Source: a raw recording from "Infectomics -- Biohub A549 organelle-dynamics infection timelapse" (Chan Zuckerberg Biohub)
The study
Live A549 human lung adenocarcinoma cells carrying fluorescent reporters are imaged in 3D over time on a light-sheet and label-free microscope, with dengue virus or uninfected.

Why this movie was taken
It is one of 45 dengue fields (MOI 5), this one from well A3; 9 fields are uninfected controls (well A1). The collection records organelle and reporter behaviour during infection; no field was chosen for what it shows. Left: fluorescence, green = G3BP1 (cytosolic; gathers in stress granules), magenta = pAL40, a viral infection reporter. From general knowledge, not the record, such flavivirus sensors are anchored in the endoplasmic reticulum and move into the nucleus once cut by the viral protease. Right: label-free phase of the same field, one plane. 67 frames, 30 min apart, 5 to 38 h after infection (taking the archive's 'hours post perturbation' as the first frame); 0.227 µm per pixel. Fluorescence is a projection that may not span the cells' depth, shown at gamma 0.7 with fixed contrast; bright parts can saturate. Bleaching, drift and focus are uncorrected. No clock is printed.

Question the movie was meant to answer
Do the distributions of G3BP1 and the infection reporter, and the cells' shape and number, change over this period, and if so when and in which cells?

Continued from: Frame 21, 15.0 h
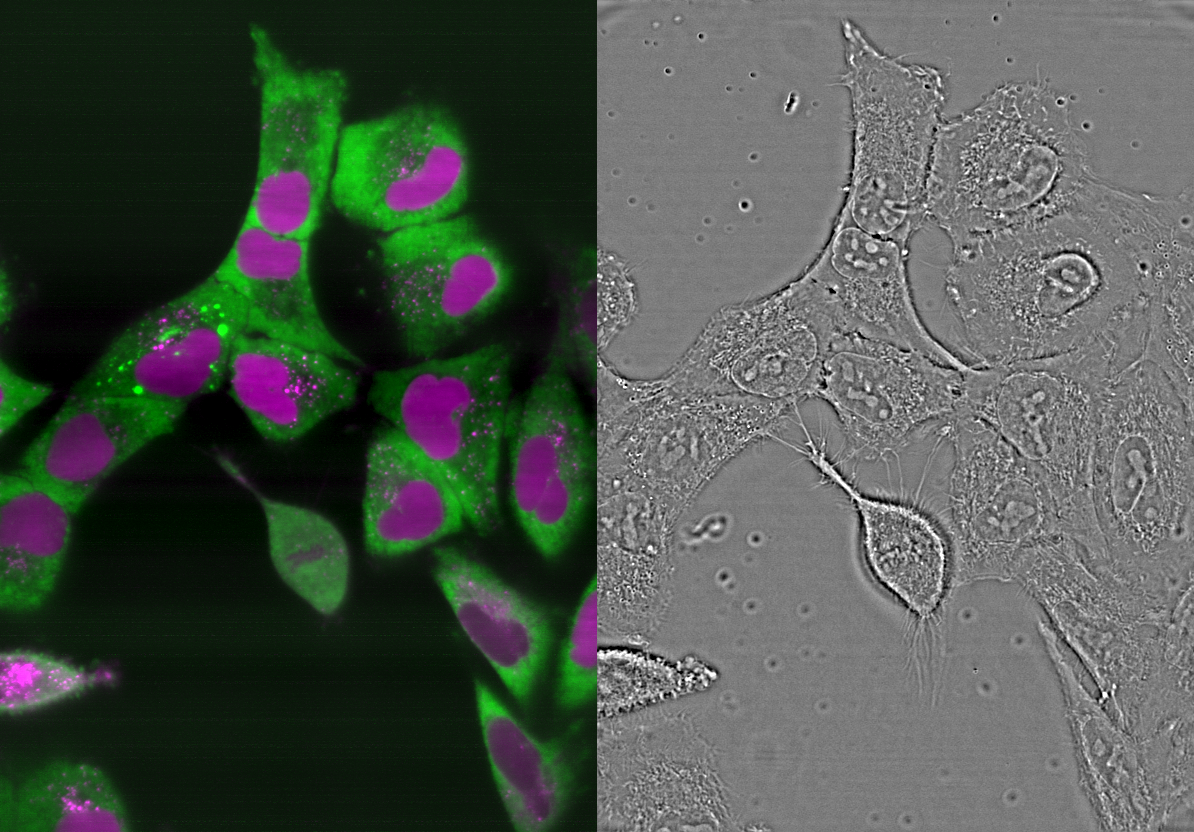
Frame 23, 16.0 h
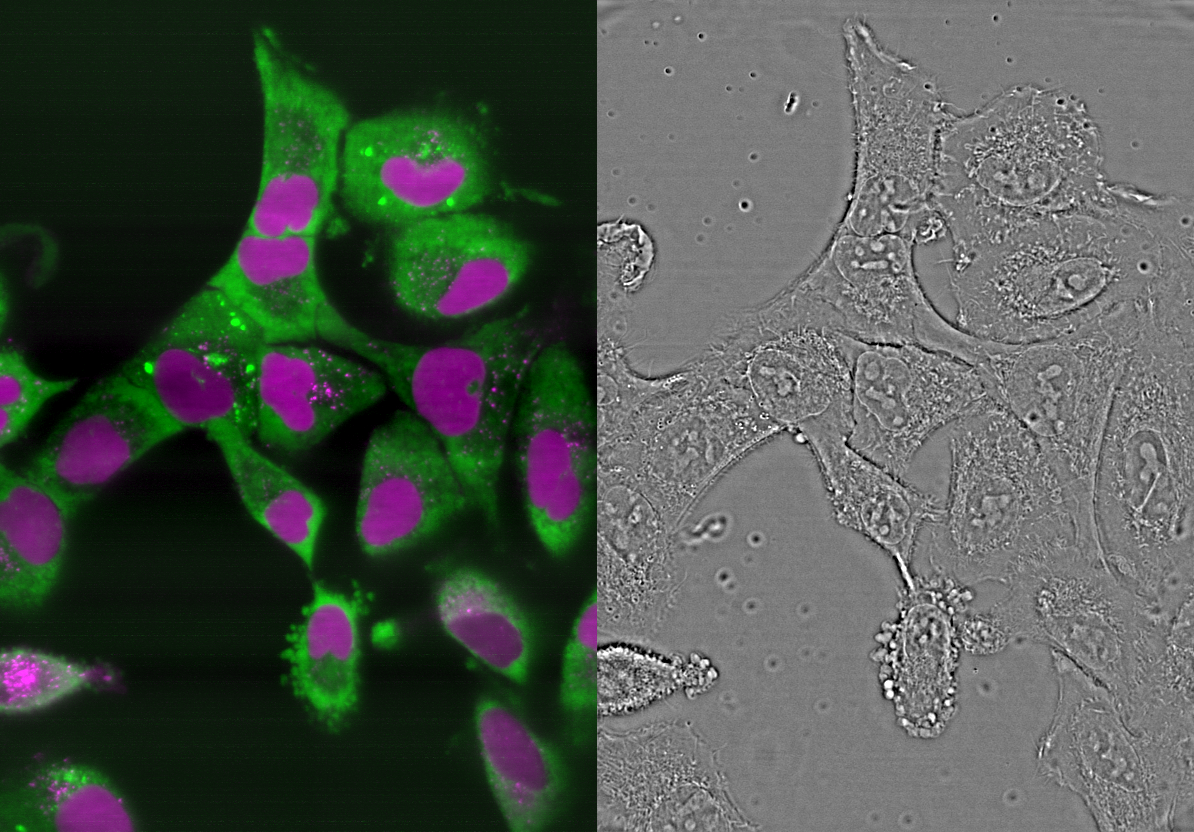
A second cell, the upper-right one, has now condensed G3BP1, so the response is spreading among cells without being field-wide. It was smooth at 15.0 h, held many small foci by 15.5 h, and by 16.0 h had fewer, larger ones near the nucleus, consistent with stress granules fusing as they mature. The first responder keeps its foci, though some have moved or dispersed. Both cells have nuclear pAL40 well above the signal around the nucleus, but the upper-right cell's nucleus is more than twice as bright, and other bright-nucleus cells stay smooth. Granules therefore occur in reporter-positive cells without scaling with the amount released. Viral RNA sensing remains a candidate trigger, but unproven.

The lone cell divided by 15.5 h, confirming metaphase. Its daughters, still joined by a thin bridge, regained nuclear pAL40, which brightened by 16.0 h. The upper daughter stopped blebbing and spread to the cluster; the lower still blebs, probably as it respreads.

The left paired cell's nuclear pAL40 rose while its G3BP1 dimmed and it flattened, making thickening a poor explanation and favouring real nuclear accumulation.

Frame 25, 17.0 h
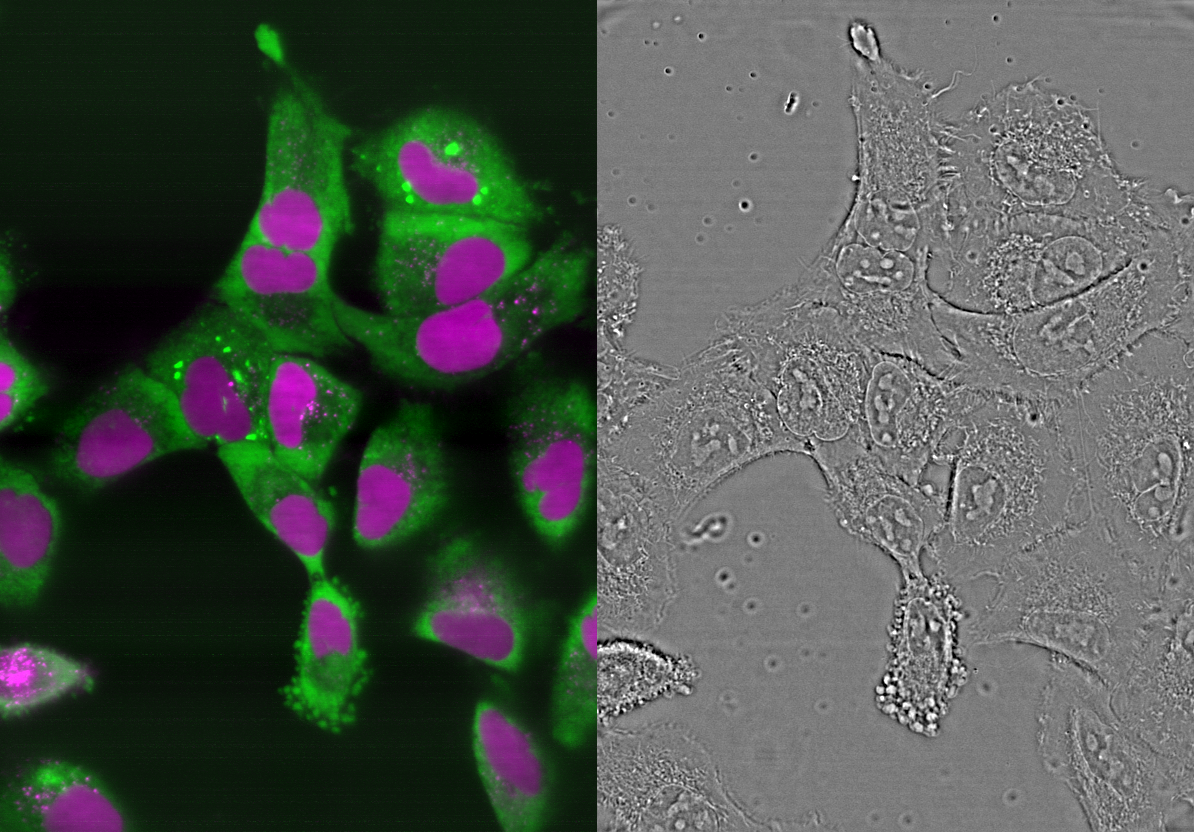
The G3BP1 response is maturing in the two cells that already had it, with no clear new responder. In the upper-right cell, the diffuse patch in the nuclear concavity became one bright focus by 16.5 h, and by 17.0 h the foci sat close to the nucleus, some in pairs. This fits stress granules being transported inward and fusing. The first responder's foci keep rearranging, so its assemblies are mobile, not one growing aggregate. The bottom-left cell has patchy G3BP1 I cannot separate from thick folds. Cells with equally bright nuclear pAL40 stay smooth, so reporter release alone still does not predict granules.

The indented-nucleus cell withdrew its lower extension and repolarised up and right, carrying its nucleus against the upper-right cell's neighbour. The elongated cell's outer daughter gathered its tip into a G3BP1-filled bulb, probably a retracting end.

The lone cell's upper daughter broadened, but its lower daughter still blebs. Slow respreading remains possible, as its nucleus retains pAL40, but early damage is now a stronger alternative.

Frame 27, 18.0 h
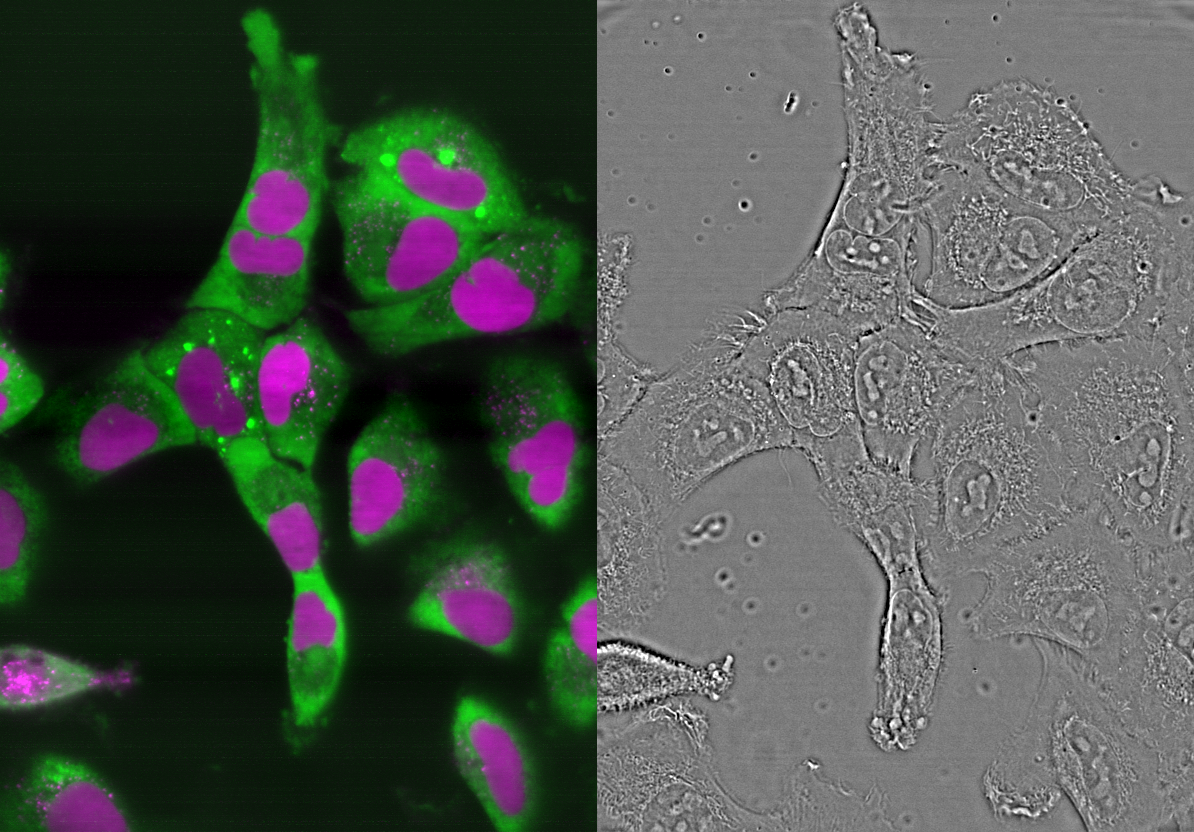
G3BP1 condensation is now visibly reversible in a third cell. The elongated cell's outer daughter was smooth at 17.0 h, had several bright foci around its nucleus at 17.5 h, and was smooth again by 18.0 h. Such rapid dissolution fits stress granules better than irreversible aggregates. Granules oscillate in hepatitis C virus-infected cells as translation stalls and recovers, but this single pulse shows no cycle and does not prove infection. Its nuclear pAL40 stayed high throughout. The first responder keeps mobile foci, while the upper-right cell now has about three large ones, consistent with continued fusion.

The lower-right cell's daughters, whose nuclei excluded pAL40 after division, have now filled them: the signal nearly doubled between 16 and 18 h, approaching that in the paired cells. Reporter release is therefore asynchronous by several hours, and the bright nuclei are not only a pool inherited from the mother. The spindle-shaped left-edge cell alone keeps a clearly dark nucleus.

The lone cell's lower daughter still blebbed at 17.5 h but had lost nearly all its blebs by 18.0 h, lengthening against its sister with only a few left at its far end. This reverses my leaning at 17.0 h and favours slow post-mitotic recovery over damage. The outer daughter's bulb also gave way to a broader extension, so it was not simply a retracting end.

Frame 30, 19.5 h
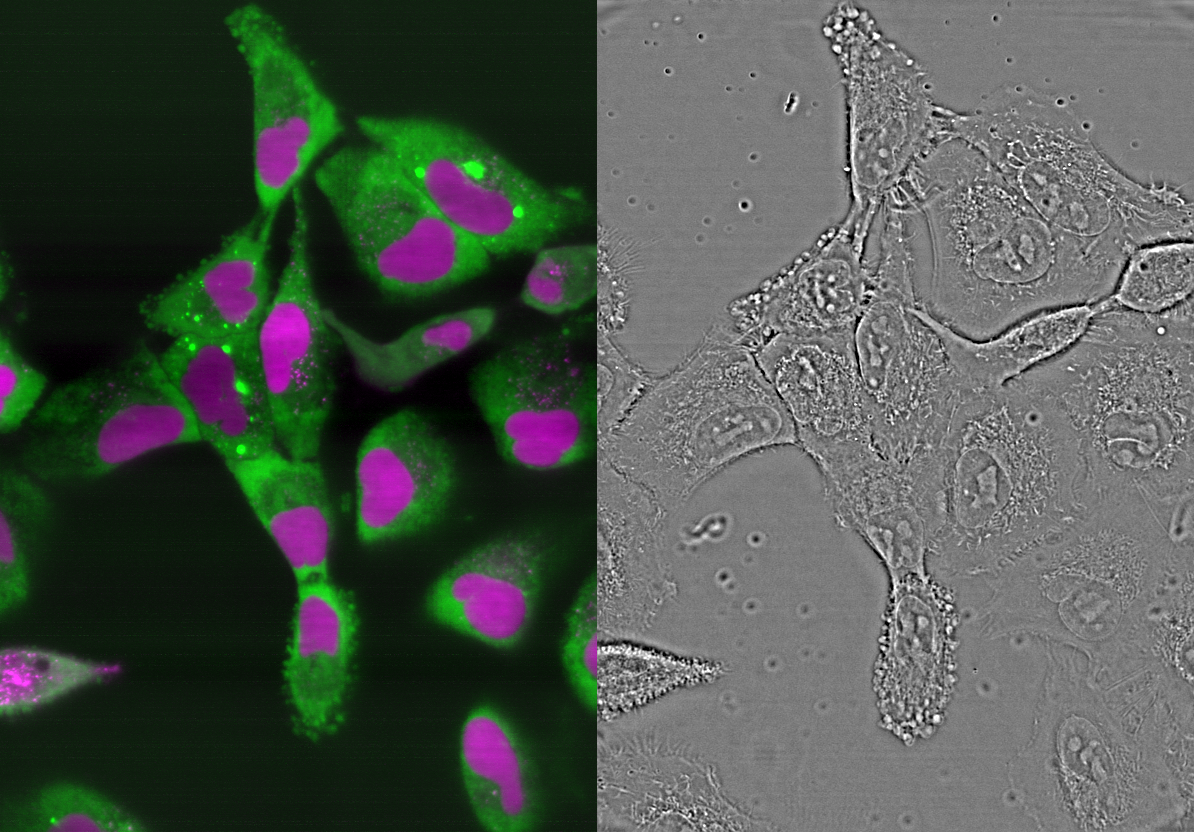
G3BP1 condensation has probably reached a fourth cell, and another cell has divided. The elongated cell's inner daughter was largely smooth at 19.0 h but held many small foci by 19.5 h, fitting new stress granules; its sister, which pulsed earlier, stays smooth. The two pulled apart after 18.5 h, leaving thin strands, and both now bleb at their free edges. The first responder and upper-right cell keep their foci.

The indented-nucleus cell, which had moved to the bottom of the upper-right group, began retracting at 18.5 h, was round by 19.0 h with nuclear pAL40 dispersed, and by 19.5 h had two daughters with nuclear pAL40 restored. One is respreading toward the cluster along its mother's retraction fibre. Bright nuclear reporter again did not prevent division.

The lone cell's lower daughter was blebbing over its whole surface by 18.5 h and still is, so my 18.0 h reading of recovery was premature. Its intact nucleus and retained G3BP1 argue against lysis; fluctuating cortical contractility or early damage remains possible.

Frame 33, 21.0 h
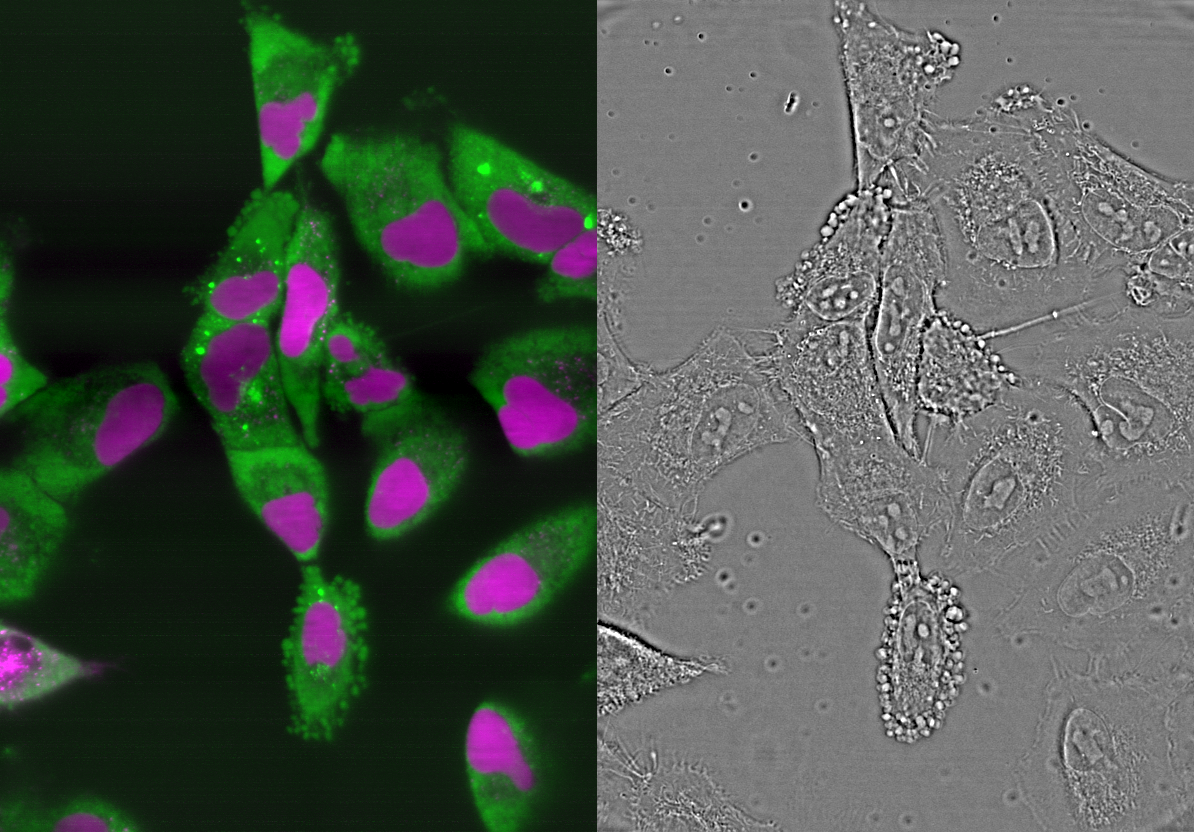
The newest daughters are finishing separation while the G3BP1 condensates persist. By 20.0 h the inward-moving daughter had flattened against the cluster, and its G3BP1 looks brighter, as in earlier post-mitotic cells. A long, straight thread still runs back toward its sister, with a bead along it, probably a stretched intercellular bridge and midbody remnant. Its nucleus was constricted at 20.0 h and by 20.5 h showed a small separate body beside the main one. Both contain pAL40, so each probably has an import-competent envelope; a micronucleus from missegregation or a nuclear lobe joined out of view fits better than apoptotic fragmentation. Its mother's nucleus was already indented at 5 h, so an irregular nucleus in this lineage need not be a consequence of infection.

The inner daughter kept its foci throughout, strengthening the case for a fourth responder. It blebbed vigorously, then extended toward its sister by 21.0 h. The first responder's and upper-right cell's foci keep rearranging. The lone cell's lower daughter, still blebbing, has shown discrete bright G3BP1 spots near its neck since 20.0 h, more likely new granules than thick folds because they persist as it changes shape. Its nucleus stays intact.

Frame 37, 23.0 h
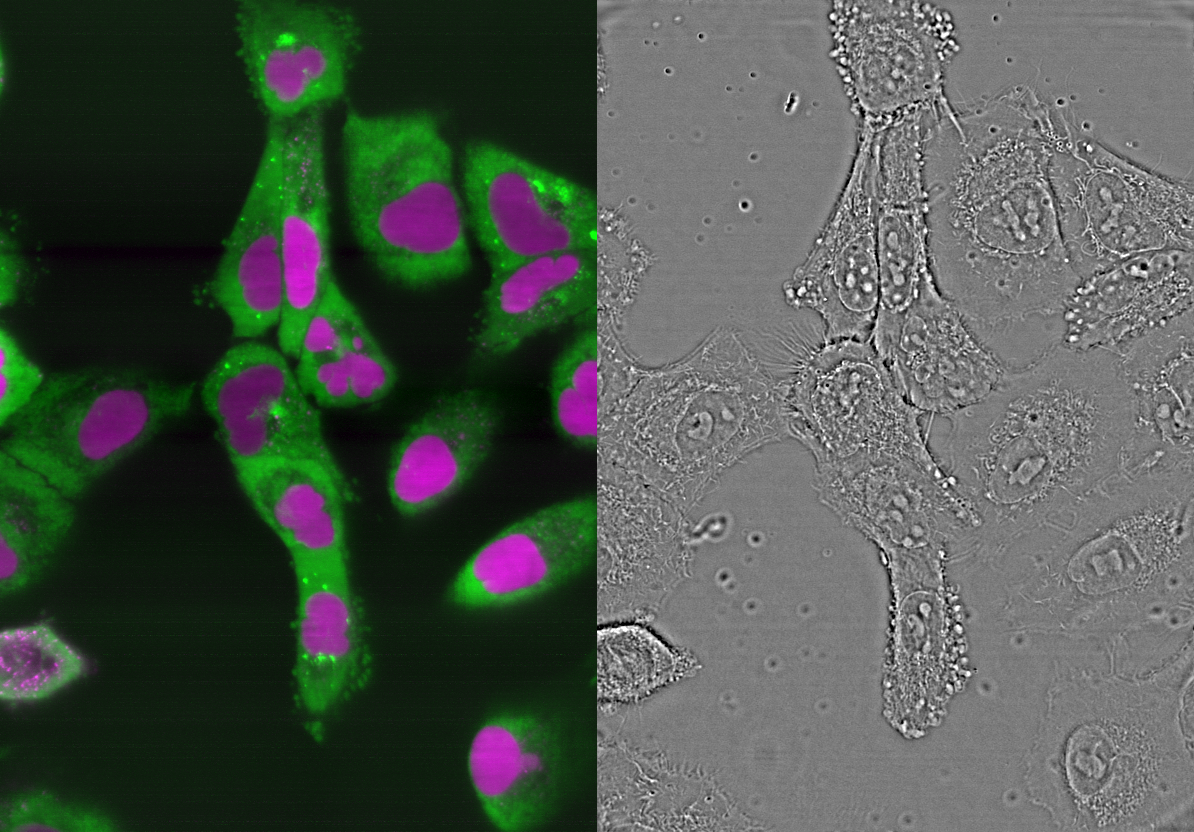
G3BP1 condensation has returned in the elongated cell's outer daughter, the cell whose first pulse dissolved at 18.0 h. Small foci appeared by 22.0 h and a bright patch above its nucleus by 22.5 h, persisting at 23.0 h. This fits repeated stress-granule assembly, as in the hepatitis C cycles, although the cell also contracted and blebbed, so thickening may add brightness. Its inner sister stretched up to meet it, and its foci became fewer and smaller. The first responder and upper-right cell keep theirs.

The lone cell's lower daughter is a probable fifth responder, with distinct foci beside both nuclear poles by 23.0 h. It has lost many blebs and broadened its contact with its sister, favouring recovery again.

The thread joining the newest daughters was still visible at 22.0 h but gone by 22.5 h, probably through abscission or breakage. The inward daughter had stopped blebbing and spread. Its nucleus became multilobed, yet every body retains pAL40 and G3BP1 stays smooth, supporting a mitotic or post-mitotic nuclear defect over apoptosis.

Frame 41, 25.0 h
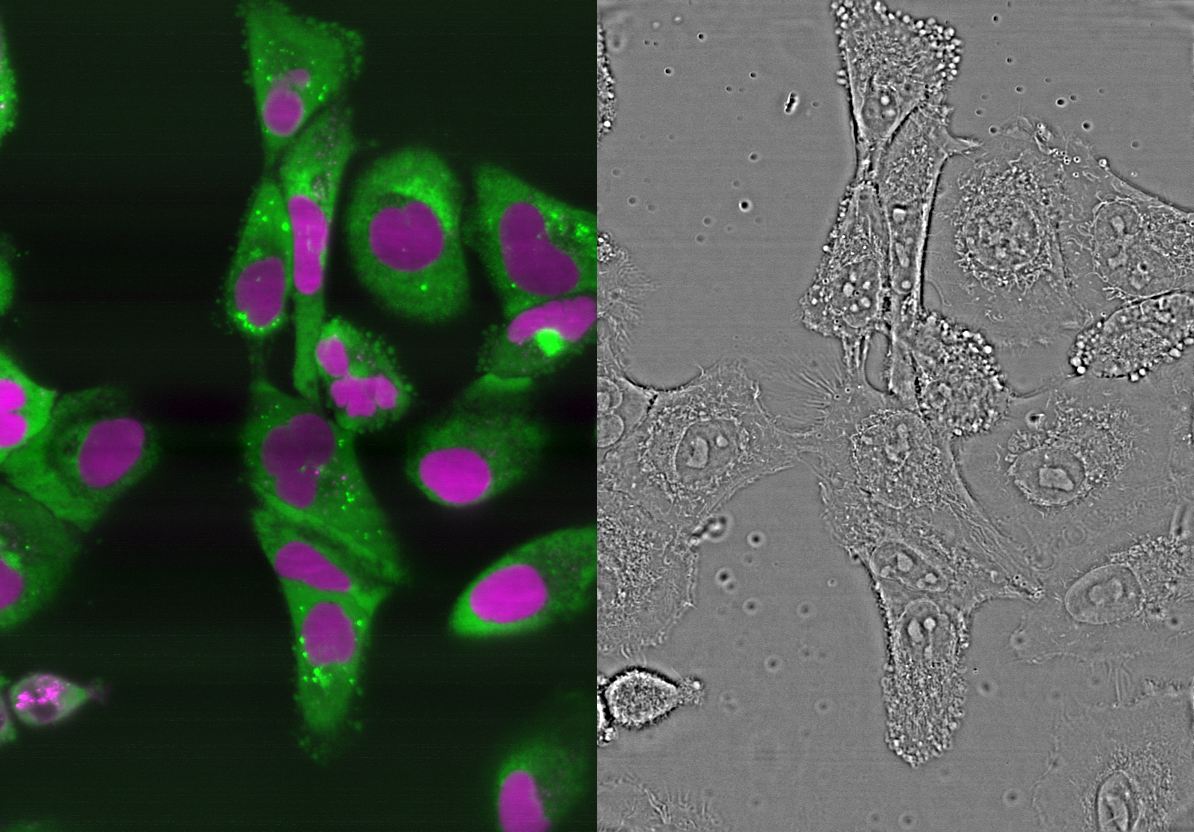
G3BP1 assemblies are now turning over on different timescales in different cells. The first responder, a notched-nucleus cell now lying above the lone cell's daughters, had lost its scattered foci by 24.0 h, keeping only a patch in the nuclear notch. At 24.5 h dozens of small foci appeared throughout its cytoplasm, and far fewer remained by 25.0 h, so the earliest cell to respond also assembles repeatedly. These foci are smaller than its first ones. They could be a fresh stress-granule pulse or RNase L-dependent bodies, small round G3BP1 condensates that dsRNA induces in A549 cells without PKR [PMC7008361]. The elongated cell's outer daughter also lost its bright patch after 23.5 h, although it flattened meanwhile. Its inner sister instead gathered more foci below its nucleus as it retracted.

A slower response began in the blebbing cell beneath the upper-right cell, probably the outward newest daughter. Diffuse G3BP1 beside its nucleus at 23.5 h became a compact, very bright mass by 24.5 h. Such a large juxtanuclear assembly could be fused granules or an aggresome-like deposit. Its nucleus is also lobed, supporting a shared division defect, but its presumed sister contracted and resumed blebbing by 25.0 h, so death is less easily excluded.

The punctate, dark-nucleus cell at the left edge rounded on retraction fibres at 24.0 h with a dark centre, probably chromosomes, and by 25.0 h two smaller cells lay there, so it probably divided. Elsewhere nuclear pAL40 persists through these changes, so pulses do not track reporter release.

